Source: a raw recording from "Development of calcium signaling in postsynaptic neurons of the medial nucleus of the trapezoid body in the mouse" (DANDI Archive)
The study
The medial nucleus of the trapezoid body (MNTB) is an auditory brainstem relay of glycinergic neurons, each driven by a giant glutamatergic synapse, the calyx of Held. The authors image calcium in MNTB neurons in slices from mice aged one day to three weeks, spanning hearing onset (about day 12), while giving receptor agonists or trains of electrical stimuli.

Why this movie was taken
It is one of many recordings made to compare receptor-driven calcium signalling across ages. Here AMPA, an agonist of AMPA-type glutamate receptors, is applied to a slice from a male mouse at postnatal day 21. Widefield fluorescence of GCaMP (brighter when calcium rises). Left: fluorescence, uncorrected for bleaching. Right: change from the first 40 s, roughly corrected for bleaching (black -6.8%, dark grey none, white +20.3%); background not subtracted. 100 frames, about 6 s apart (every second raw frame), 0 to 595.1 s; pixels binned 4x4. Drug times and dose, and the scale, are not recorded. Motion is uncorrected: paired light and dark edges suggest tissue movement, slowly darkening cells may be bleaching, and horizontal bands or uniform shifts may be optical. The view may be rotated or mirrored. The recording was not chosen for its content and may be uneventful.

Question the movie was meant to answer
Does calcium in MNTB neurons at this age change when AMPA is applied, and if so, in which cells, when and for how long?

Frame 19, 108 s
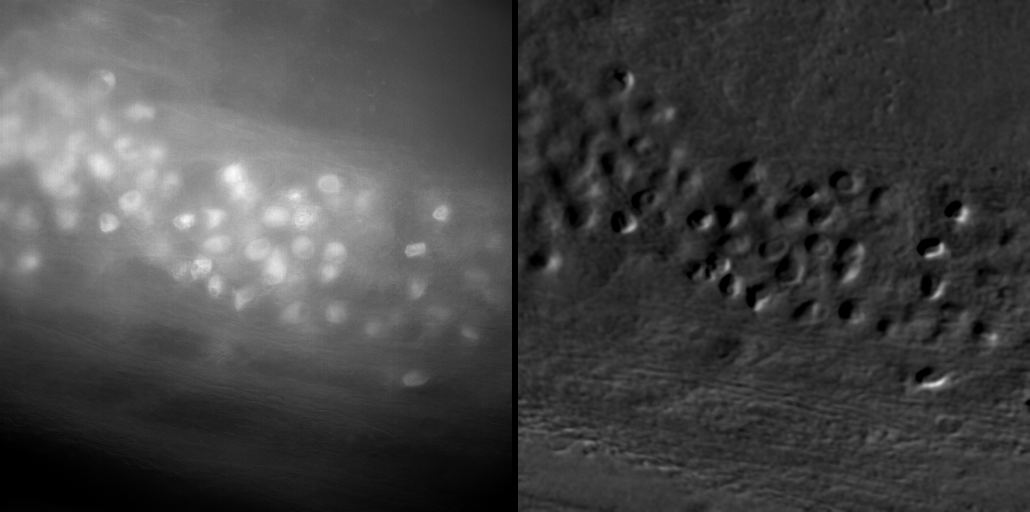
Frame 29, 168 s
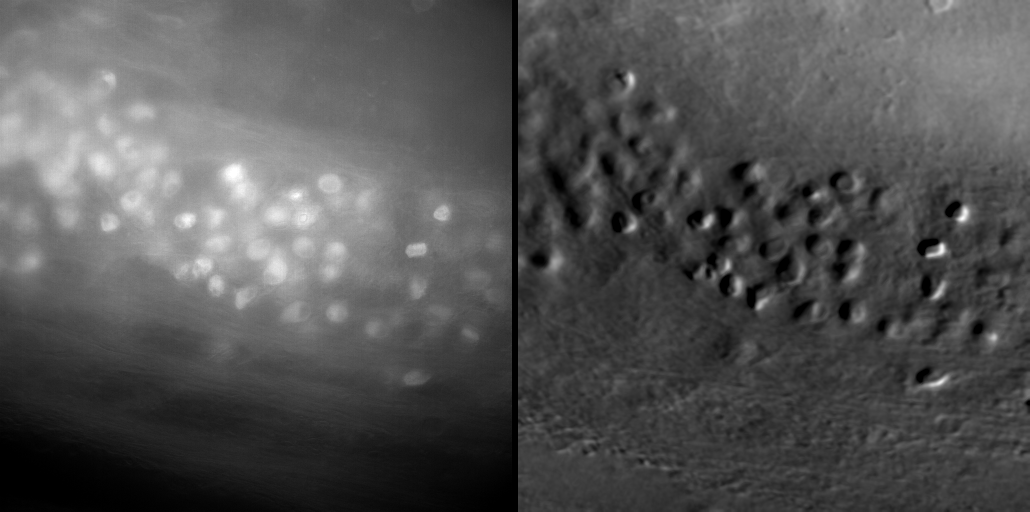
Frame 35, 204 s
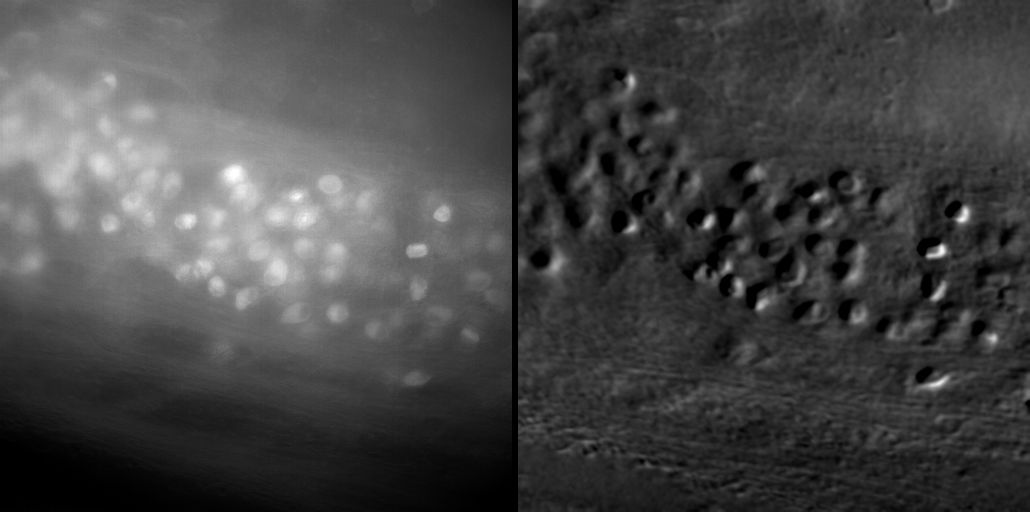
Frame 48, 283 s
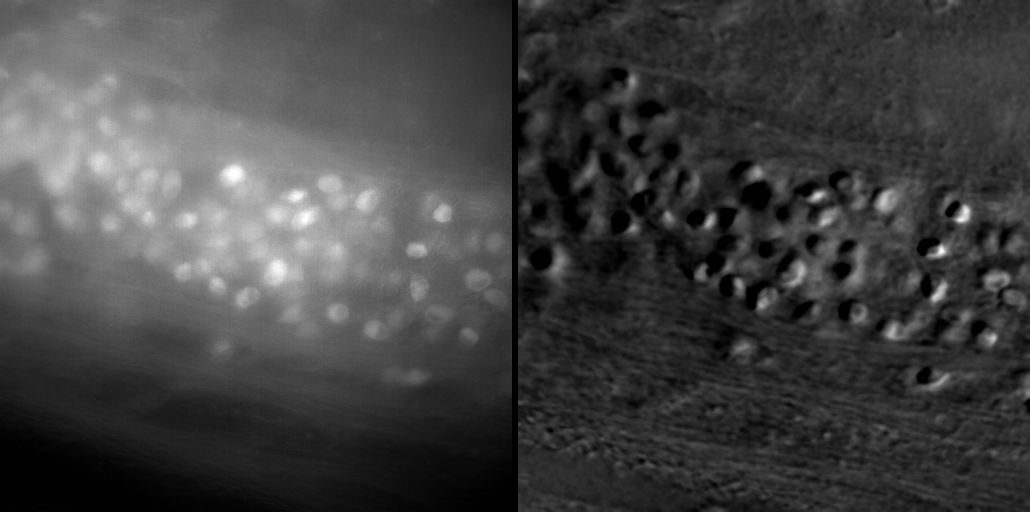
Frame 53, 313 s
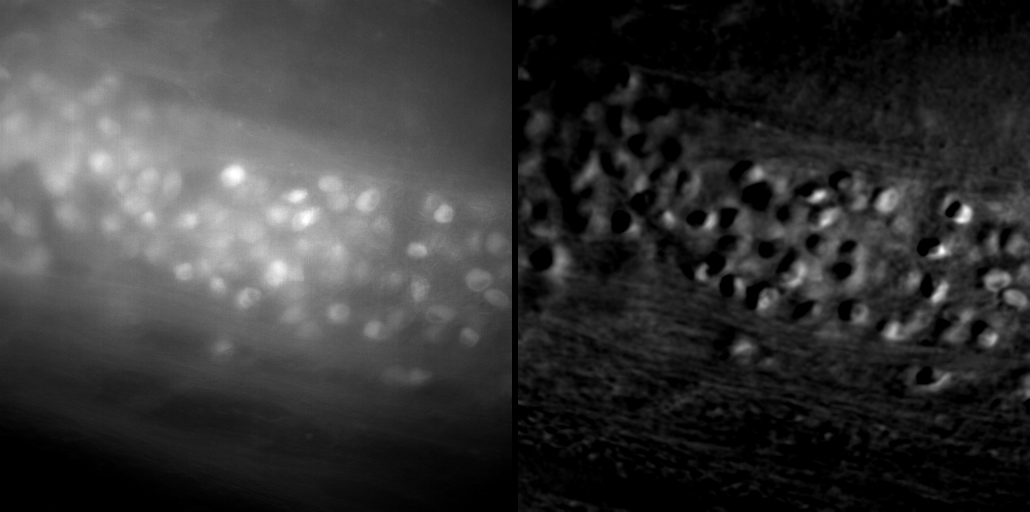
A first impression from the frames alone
The strongest AMPA-associated calcium signal is outside the MNTB and only on one side of it. Seen: at 168 s the tissue above the nucleus brightens by about 8%, against about 3% in the nucleus and much less in the fibre tracts below. The glow follows the upper border of the nucleus, includes some discrete cell bodies, and outlasts the nuclear signal (about 228 s against 210-216 s). Established: many neurons and some glia carry AMPA receptors, and MNTB neurons at this age buffer calcium and limit firing strongly. Inference: a non-principal population (neighbouring neurons, their dendrites, or glia) may respond to AMPA more than the mature calyx targets do. Dimmer resting fluorescence, which inflates fractional change, and earlier drug access are the main alternatives.

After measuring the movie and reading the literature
AMPA brightened tissue beside the nucleus most
In this brain slice, and in one of three others where it could be tested clearly, tissue beside an auditory relay nucleus brightened more than the nucleus during AMPA treatment, and most of the glow over the nucleus could not be traced to its individual cells; why is untested.

What could not be tested comes first: there is no blocker, TTX, vehicle or optical section for this slice, so what causes the glow and which cells make it are inferred.

What is seen is solid for this movie. During the AMPA-associated rise, tissue above the nucleus gains about 155 raw units (7.6%) and the nucleus 62 (2.4%), so the difference is not a percentage effect of dim tissue. The glow follows the tilted edge of the nucleus, whereas the flicker in this recording fills horizontal bands, and the difference remains in a flicker-free strip. Six discrete positive objects lie outside, with none in ten matched control intervals. The claim that the glow outlasts the nuclear signal failed: half-decays overlap, 24-36 s.

It is not general. Of three other testable AMPA movies, one repeats it clearly (P7: 9.0% outside, 1.4% in the nucleus), one weakly with motion (P21), and one shows the opposite (P21: 5.6% outside, 8.7% in the nucleus). Because the clearest repeat is from a P7 animal, mature buffering in MNTB cells is not needed to explain it.

Inside the nucleus, 47 somata rise by 66 units on average, but only 3.7 more than their surroundings (CI -2.0 to 9.8; drift-corrected 5.9, CI 0.7 to 11.6); 3 of 47 stand out. At P7, 73 somata rise by 48, local 1.0 (CI -3.0 to 5.3), 6 standing out. Most of the nuclear rise is therefore not resolvable to in-focus somata. The nuclear rise also falls smoothly away from the bright border, which suggests spill-over of light. Against this, in the slice whose cells clearly respond (8 of 16 above 3 sd) the local share was also only 4-17%, so nuclear neuropil or deeper cells may contribute.

The indicator is driven by GlyT2-Cre, so other glycinergic neurons and their processes are the likeliest source; at P7, cells with processes are visible outside. Poor condition or saturation of MNTB cells in these two slices remains possible: the paper's mean MNTB responses are much larger (23.0% at P7, 9.1% at P21).

The paper measures MNTB cells only, describes no local background subtraction, and does not mention the surround in the text read. That neuropil light mixes into somatic signals is well known (PMC6338468, PMC5823956). What remains is a modest slice-dependent observation, useful mainly as a caution to subtract local background.

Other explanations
1. MNTB cells in these two slices unhealthy or indicator-saturated: not excluded, about 20%. For: paper means for MNTB are 23.0% (P7) and 9.1% (P21), well above these slices; rec_16244155 and rec_16244118 have responding somata. It would explain the weak nucleus but not the bright surround.
2. Intrinsic optical change, swelling or flavoprotein autofluorescence for the diffuse part: untested, about 12%. Against: discrete objects and processes.
3. Local drug concentration or depth differences: onset differs by at most about one frame; size effect not excluded, about 7%.
4. Flicker: wrong shape, about 3%.
5. Dim baseline inflating percentages: absolute change is also larger, about 2%.
6. Indirect network or axon-terminal activation: not separable without TTX; a variant of the main account.
7. Glia: unlikely with GlyT2-Cre, not tested, about 3%.

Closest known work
Nearest, opened: PMC13679670, same data; AMPA calcium responses in MNTB fall with age; surround not described in the text read.
PMC6338468 (passages opened): one-photon GCaMP somatic signals ride on neuropil signal; same kind of optical mixing, striatum, no agonist.
PMC5823956 (passages opened): out-of-focus neuropil contaminates somatic ROIs; same principle, two-photon.
PMC4162373 (search within it found nothing; abstract only) and PMC4114201 (abstract only): other glycinergic sources near MNTB; anatomy or synaptic physiology, no AMPA imaging.
Left as new: only the direct comparison of AMPA-associated brightening in the MNTB and its border, in a few slices; not found in searches 24, 25, 30, 35.

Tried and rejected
Flicker as the cause (wrong shape). Fractional inflation (absolute change also larger). Longer duration outside (not confirmed). Age-specific account (P7 shows it). Electrical movie (uninformative).
RESULTS AGAINST MY READING: rec_16244155 is opposite; its local share is also low, 4-17%; drift-corrected local change in this movie is slightly positive with every ring size (+4.5 to +5.9, CIs just above 0); rec_16244237 gives a negative drift-corrected local value (-7.5, CI -14.2 to -0.3) with large motion noise, so cannot be used; nuclear positive blobs (11 here, 15 at P7) exceed control means, so some nuclear cells do respond; negative blobs also appear (8 and 8), showing motion residue.
PROCESSING: the view is a widefield excerpt (every second raw frame, 4x4 binning, 8-bit, display gamma, no motion correction). Widefield imaging itself superimposes depth and can produce the diffuse nuclear rise. Binning, frame skipping and display scaling are uniform over the field and cannot create a one-sided glow; the region-wise bleaching correction applies only to the right panel, and my measurements use the left. The camera offset is unknown, so offset-corrected percentages are not relied on. Region masks were hand-set. The earlier version used other2 and other3 maxima over the whole field; a check replaces them with nucleus-only maxima.

